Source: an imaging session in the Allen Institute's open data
# Two pictures quiet most inhibitory neurons in a patch of visual cortex, and a blank screen releases them

One might expect inhibitory neurons in visual cortex to work hardest when there is something to see. In this mouse, many did not. Three quarters of them sank to a low level when either of two particular photographs was being flashed, and stayed there through the grey gaps between flashes. They sat higher under the other photographs. When the flashes ended and the screen stayed blank, about a third of these cells rose far higher still. A small set of cells, commonest in the deepest planes, did the reverse.

Each picture thus set a standing balance between two camps of inhibitory cells. Running lifted both camps together, and most changes of picture briefly excited both, whether or not the mouse reported them. All of this comes from one hour in one animal.

## The circuit and the experiment

Cortical inhibitory neurons come in several families. Parvalbumin cells inhibit the cell bodies of excitatory neurons, and somatostatin cells inhibit their dendrites. VIP cells mainly inhibit other inhibitory cells, especially somatostatin cells, which inhibit them in return. Layer 1, just below the surface, has its own slow-acting types. Because these families suppress one another, more visual input need not mean more activity in all of them.

Here the calcium indicator jGCaMP8s was targeted to inhibitory neurons of every family, so no cell's family is known. Eight planes of primary visual cortex, each 400 µm across and lying 32 to 324 µm deep, were imaged about 9.5 times a second. They span layer 1 and layer 2/3 and held 554 usable cell bodies. The topmost plane drifted in focus, so its numbers are the least secure. Activity is given as ΔF/F, the fractional brightening of a cell above its own baseline. That baseline is not silence, so half the ΔF/F does not mean half the spikes.

The mouse, a female nearly five months old, was at the first stage of training that uses natural pictures. One of eight pictures, matched in mean brightness, was flashed for 250 ms every 750 ms, with grey in between. After typically ten seconds the picture changed, and a prompt lick earned a drop of reward. She reported 18 of 26 changes in the first ten minutes, amid much premature licking, but only 47 of 269 overall, and none in the last quarter of an hour. Twenty further changes brought a free reward, for which she always licked. She licked at 4 of 39 sham changes. Meanwhile her median running speed grew from 6 to 36 cm/s. For much of the hour, then, this was the cortex of a running animal that seldom answered.

## Two pictures lower three quarters of the cells

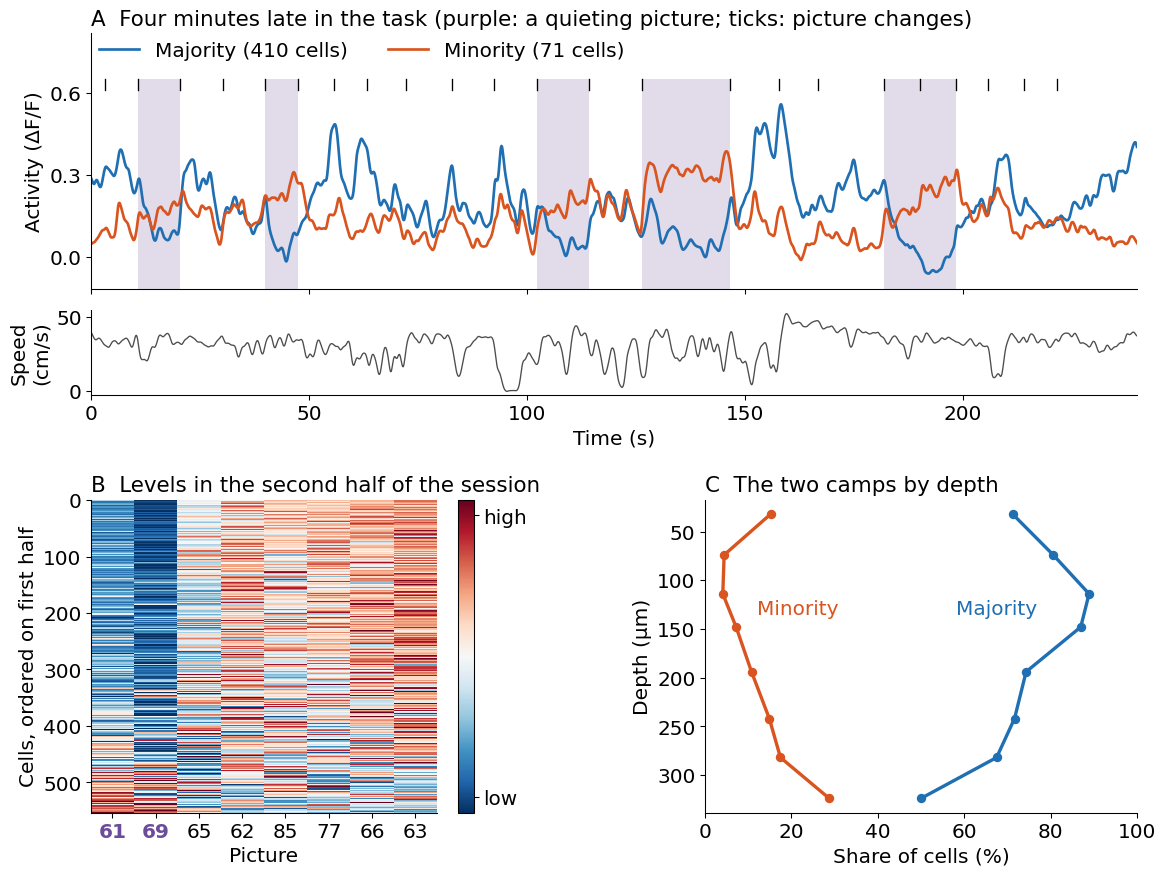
The cells largely agreed about the pictures. Once a picture had been repeated a few times, mean activity during running settled at 0.14 under two of them, numbers 61 and 69 of the standard set. It settled at 0.25 to 0.30 under five others, and at 0.22 under the eighth. I will call the two "quieting" and the five "permissive".

Of the 554 cells, 410 (74%) were reliably lower under the quieting pictures. This majority fell from 0.30 to 0.11, and its typical member was 16% brighter in one condition than in the other. With the picture sequence shifted in time, at most one cell passed the same test. Virtually every cell assigned to the majority in the first half of the session kept its preference in the second.

Running and licking do not explain the drop. The mouse ran at 24 cm/s under permissive pictures and 23 cm/s under quieting ones. The difference was just as large during fast running far from any lick or reward, and it appeared in every third of the session. The glow of surrounding axons and dendrites, the neuropil, dimmed too. But 373 of the 410 cells kept the effect when that glow was subtracted in full.

Inhibitory cells are generally thought to pool input from many excitatory neighbours, which would give them a shared opinion of each picture. That opinion probably reflects what falls on this patch's small part of the visual field, so a patch elsewhere might be quieted by different pictures. Neither the pictures nor the mouse's pupil could be inspected, so the responsible feature is unknown and arousal may contribute.

## A minority, commoner at depth, moves the other way

Seventy-one cells (13%) rose under the quieting pictures, from 0.14 to 0.27. They made up 5% of cells at 74 to 148 µm and 29% at 324 µm, while the majority's share fell from 86% to 50%. The topmost plane broke the trend, with 15% minority cells. The two camps are the ends of a continuum, with no clean gap between them.

The minority's size is uncertain. Because the neuropil follows the majority, subtracting too much of it could make an indifferent cell look contrary. More was subtracted at depth, and with equal subtraction throughout the deepest share was 22%. Twenty-seven cells rose with no subtraction at all, against the dimming of everything around them. These are the secure core, and they were scattered from top to bottom.

Other work suggests identities. VIP and somatostatin cells have complementary contrast preferences, with VIP cells favouring weak stimuli and often being suppressed by strong ones (Millman et al., 2020, eLife). My guess is that the quieting pictures are strong stimuli for this patch, and that they recruit somatostatin cells, which then suppress VIP, layer 1 and other inhibitory cells. The majority is too large to be VIP cells alone.

Two observations give this guess no support. First, the minority jumped at once for a quieting picture, but did so for other new pictures too. In the first flash cycle it completed 19% of its picture-specific shift, while the majority completed 24%. Second, with picture and running speed held constant, the camps did not fluctuate in opposition (correlation +0.29, or +0.05 with the neuropil fully subtracted). Shared arousal and slow calcium signals could hide direct inhibition, but the camps may simply receive different excitation.

## The level outlasts the flash and takes seconds to reset

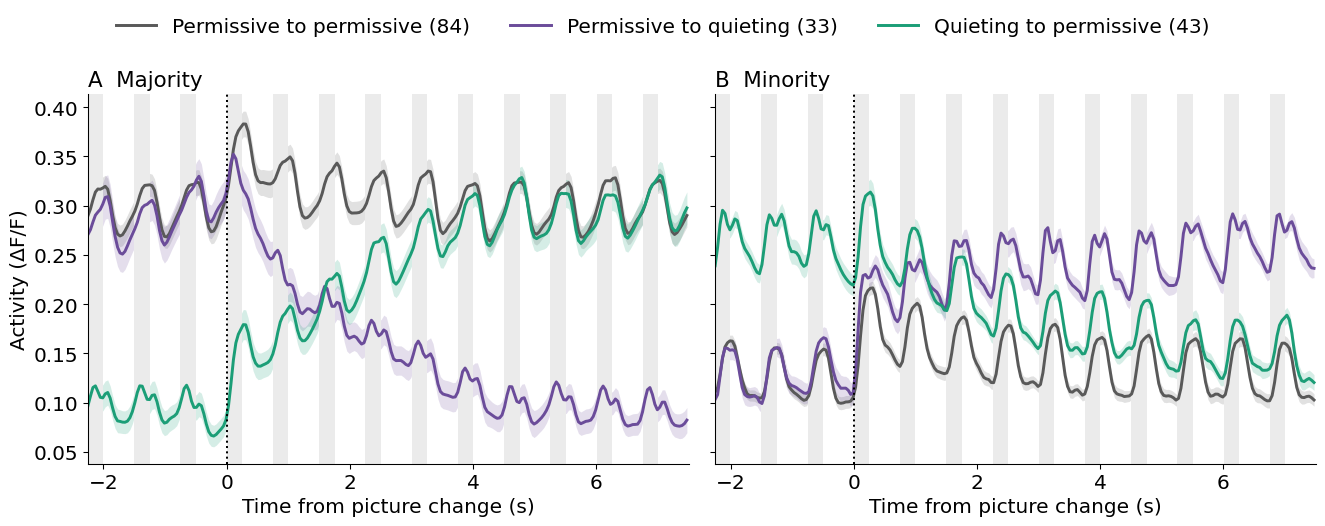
Each flash, marked by a grey stripe in the figure, put only a ripple on a much larger standing level. In the median cell, the level differed by 0.30 between its highest and lowest picture, whereas its largest flash ripple was 0.11. The difference between permissive and quieting pictures was as large late in the grey gap as over the whole cycle. Activity in a single gap identified which of the eight pictures was being repeated with 99% accuracy, in stretches of the session held out for testing. The cells therefore carried much more than one shared high-or-low signal.

After a change, the majority needed 1.7 s to fall halfway to its new level and 1.5 s to rise halfway. It settled after about four seconds, or six flashes. Majority cells above 200 µm were slower than those below, with half-times of 1.8 and 1.1 s. At the fifth flash of a new picture, the population still revealed the previous picture on about 70% of occasions, where chance was 14%.

A signal that bridges the gap is what a change detector needs, and it is tempting to call this a memory. Inhibitory cells in this area are known to adapt over several seconds (Heintz et al., 2022, Nature Communications). But the cells that switched slowly were also those whose private fluctuations, unshared with the population, faded slowly (rank correlation 0.66 among 322 strongly modulated cells). Much of the lag probably belongs to the individual cell, and may be calcium lingering after spikes have stopped. The recording establishes a lasting calcium trace of the picture. It does not establish lasting firing.

## A blank screen frees the majority and drives some cells to record highs

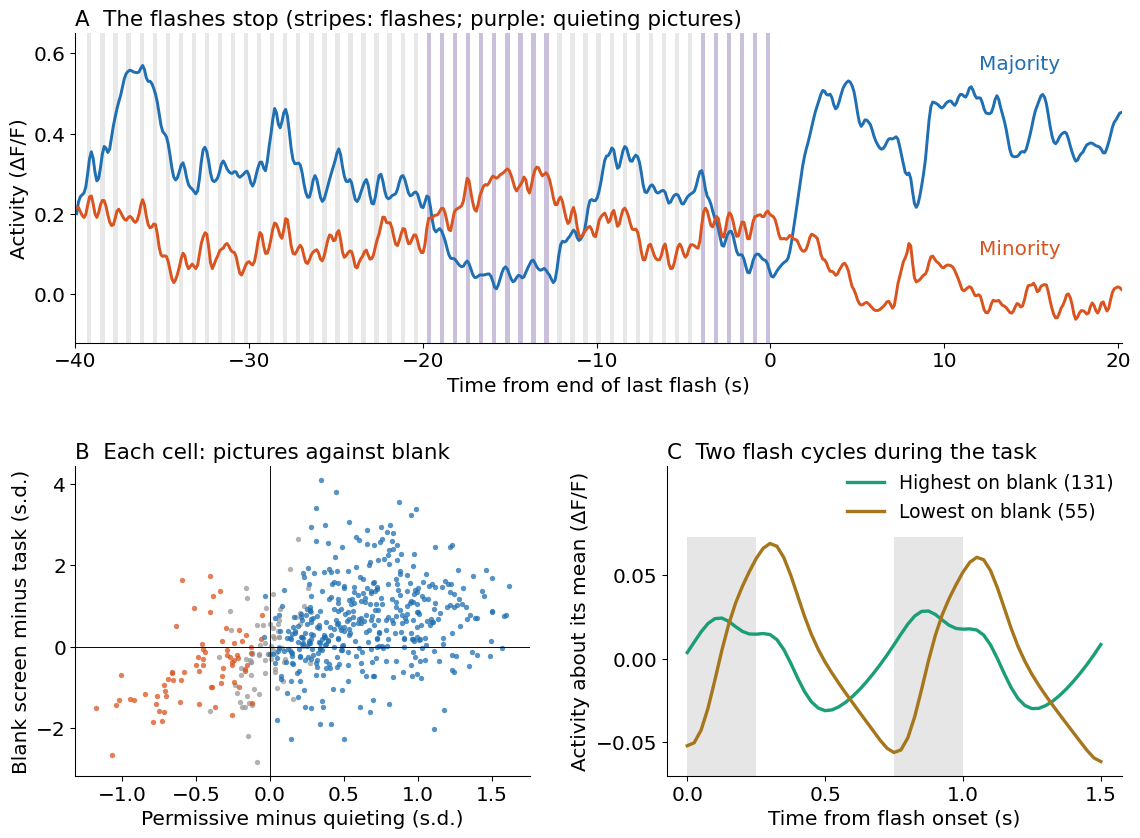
Are the quieting pictures failing to excite the majority, or holding it down? The twenty seconds after the last flash favour holding it down. The mouse kept running, at 39 cm/s compared with 36 beforehand. After about a second the majority began to climb, and it averaged 0.42 on the blank screen. In the preceding ten minutes it had averaged 0.26 under permissive pictures and 0.06 under quieting ones. The minority showed the opposite order: 0.01 on the blank, 0.10 under permissive pictures and 0.25 under quieting ones.

On the blank, 131 cells were more active than in any equally long stretch of the previous quarter of an hour. An ordinary stretch of the task set such a record in about three cells, and never in more than 69. The record-setters made up 41% of the topmost plane and 8% of the deepest. They carried almost all of the majority's overshoot, averaging 0.77, while its other members on average just regained their permissive level. Another 55 cells fell to a record low, and their share grew from 5% at the top to 21% at the bottom.

The more a cell preferred permissive to quieting pictures, the more it tended to prefer the blank (rank correlation 0.47). But a third of the majority did better under permissive pictures than on the blank, and may truly be excited by them. The blank ending happened only once, and may have surprised the mouse. The twenty blank seconds before the task favoured broadly the same cells (about 0.5), but did not clearly lift the majority above its permissive level.

Pairs of cells that fluctuated together during the task tended to do so on the blank screen. The two patterns correlated at 0.40, within the 0.34 to 0.61 found for equally short samples of the task itself.

The simplest reading is that, in a running mouse, many upper-layer inhibitory cells have a strong drive that needs no picture. Pictures subtract from that drive, some far more than others.

## The cells that favour the blank climb before each flash

In the last quarter second before a flash, 290 cells (52%) were already rising, while 158 were still falling from the previous flash. The climbers included 76% of the cells that set record highs on the blank and only 16% of those that set record lows. The latter behaved like conventional visual neurons, rising during the picture and decaying afterwards.

VIP cells in well-trained mice are known to ramp up between familiar pictures and to keep climbing when a flash is omitted (Garrett et al., 2020, eLife). Here a similar ramp was present during training, in half of a mixed inhibitory population. It was no weaker in the last third of the session than in the first, although the mouse had by then almost stopped responding.

The published ramp persisted in stationary mice, but this one depended heavily on movement. It measured 0.027 during running and 0.005 at rest. The mouse's speed itself rippled slightly with the flashes, but the ramp persisted (0.022) in cycles when she was slowing down. Among the climbers it was about 40% larger between permissive pictures than between quieting ones.

A ramp can look like anticipation. Its ties to running and to the blank screen suggest something plainer, namely recovery from suppression under a steady drive. No flashes were omitted in this session, so a timing signal cannot be excluded.

## Movement lifts both camps, mostly in one step

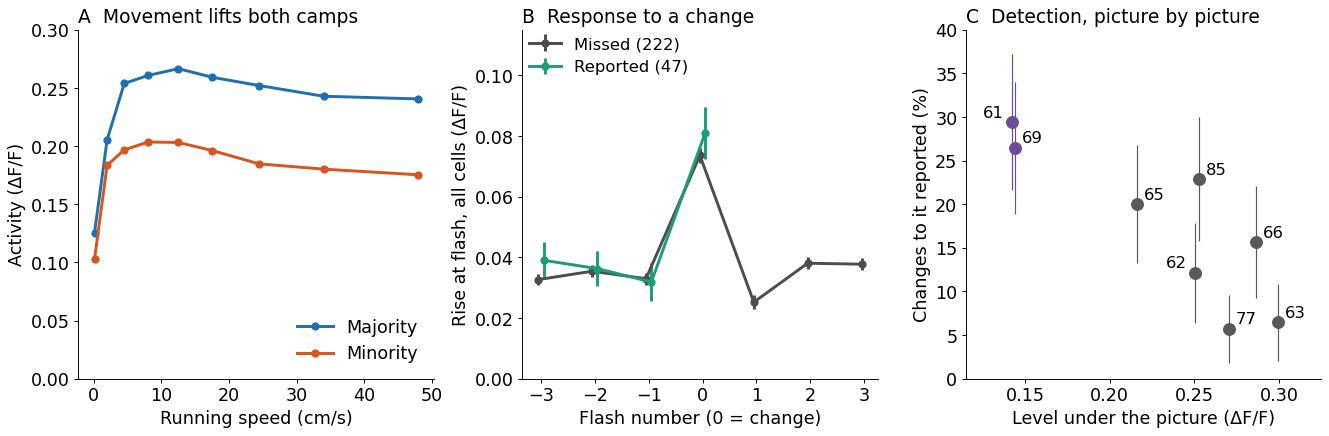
Running raised activity in 445 cells (80%) and lowered it in 38. With picture and slow drift accounted for, the population averaged 0.12 at rest, 0.24 at a walk of 3 to 6 cm/s, and 0.23 above 30 cm/s. That plateau hid opposite trends: once she was running, 145 cells rose with speed and 98 fell, each typically by 0.065 per 25 cm/s. The step from standing to walking was about the size of the picture effect, so a quieting picture cost the population as much as coming to a halt.

The two influences were nevertheless distinct. Running raised 84% of the majority and 72% of the minority, whereas pictures drove the camps apart. A cell's sensitivity to one said little about its sensitivity to the other (rank correlation 0.16).

Locomotion is known to raise activity in VIP, somatostatin and parvalbumin cells alike during visual stimulation (Pakan et al., 2016, eLife). The shared step here suggests a change of brain state, perhaps carried by acetylcholine. The mouse rested for only a tenth of the session, often around rewards, and without her pupil size movement and arousal cannot be separated.

## The cells register changes that the mouse ignores

On average, the first flash of a new picture produced about twice the usual rise. On changes that drew no lick, the population rose by 0.073, compared with 0.032 for the flash before. The excess was gone by the next flash. It was reliable in 320 cells (58%), in similar shares of both camps, and in about 200 with the neuropil fully subtracted. Changes to a quieting picture were the exception. The minority jumped by 0.11 but the majority by only 0.02, leaving the population with an ordinary rise of 0.033.

Reported changes gave nearly the same response as missed ones, 0.081. After allowing for picture, time and running, the difference was 0.006, with a standard error of 0.007. In the last quarter of an hour the mouse missed all 77 changes, yet the cells still rose by 0.069, against 0.031 for the preceding flash. Her failure to answer was evidently not a failure of the change to reach this circuit. The likely source of the extra response is a fresh set of excitatory inputs that repetition has not yet weakened.

The identity of the new picture seemed to matter to her. She reported 28% of changes to a quieting picture (19 of 68) and 13% of changes to a permissive one (21 of 166; p = 0.007). The difference survived comparison within five-minute periods. Even when she did not lick, she slowed by about 5 cm/s for a quieting picture and by only 0.3 cm/s for a permissive one. Against a neat rule, the intermediate picture slowed her most of all, by 11 cm/s.

With only eight pictures, grouped after the fact, this link is tentative. The slow fall in the majority's calcium came mostly after her half-second reaction time. My guess is that the same pictures are both conspicuous to the mouse and potent for this circuit.

## Almost no visible cell is silent or sparse

Only one of the 554 cells showed neither a flash-locked ripple nor a dependence on picture. Measured from its own lowest activity, the median cell kept 47% as much signal under its worst picture as under its best. Calcium wandered continuously instead of arriving in rare, isolated bursts. Its skewness, which is large when rare events dominate a trace, had a median of 0.38 and exceeded 2 in only nine cells even with fast noise smoothed away.

This is what steadily firing neurons should look like through a slow indicator, and it means single spikes could not be counted. Cells that never brightened may have escaped detection, and leftover neuropil signal may account for the faintest responses. Among the visible cells, information lay in graded shifts of activity that was already under way. Steady activity is also what allows a picture to be signalled by a decrease.

## What remains open

In this patch of cortex, movement lifted most of the inhibitory network, while the picture set both its overall level and which members were most active. If the guessed identities are right, a quieting picture shifts inhibition towards the dendrite-targeting somatostatin cells, and a blank screen shifts it towards the cells that restrain them. Excitatory neurons were not recorded, so the net effect on cortical output is unknown. Molecular identification of the 27 secure minority cells would test the guess most directly. Electrical recording would show whether the standing level is sustained firing or only its calcium afterglow.

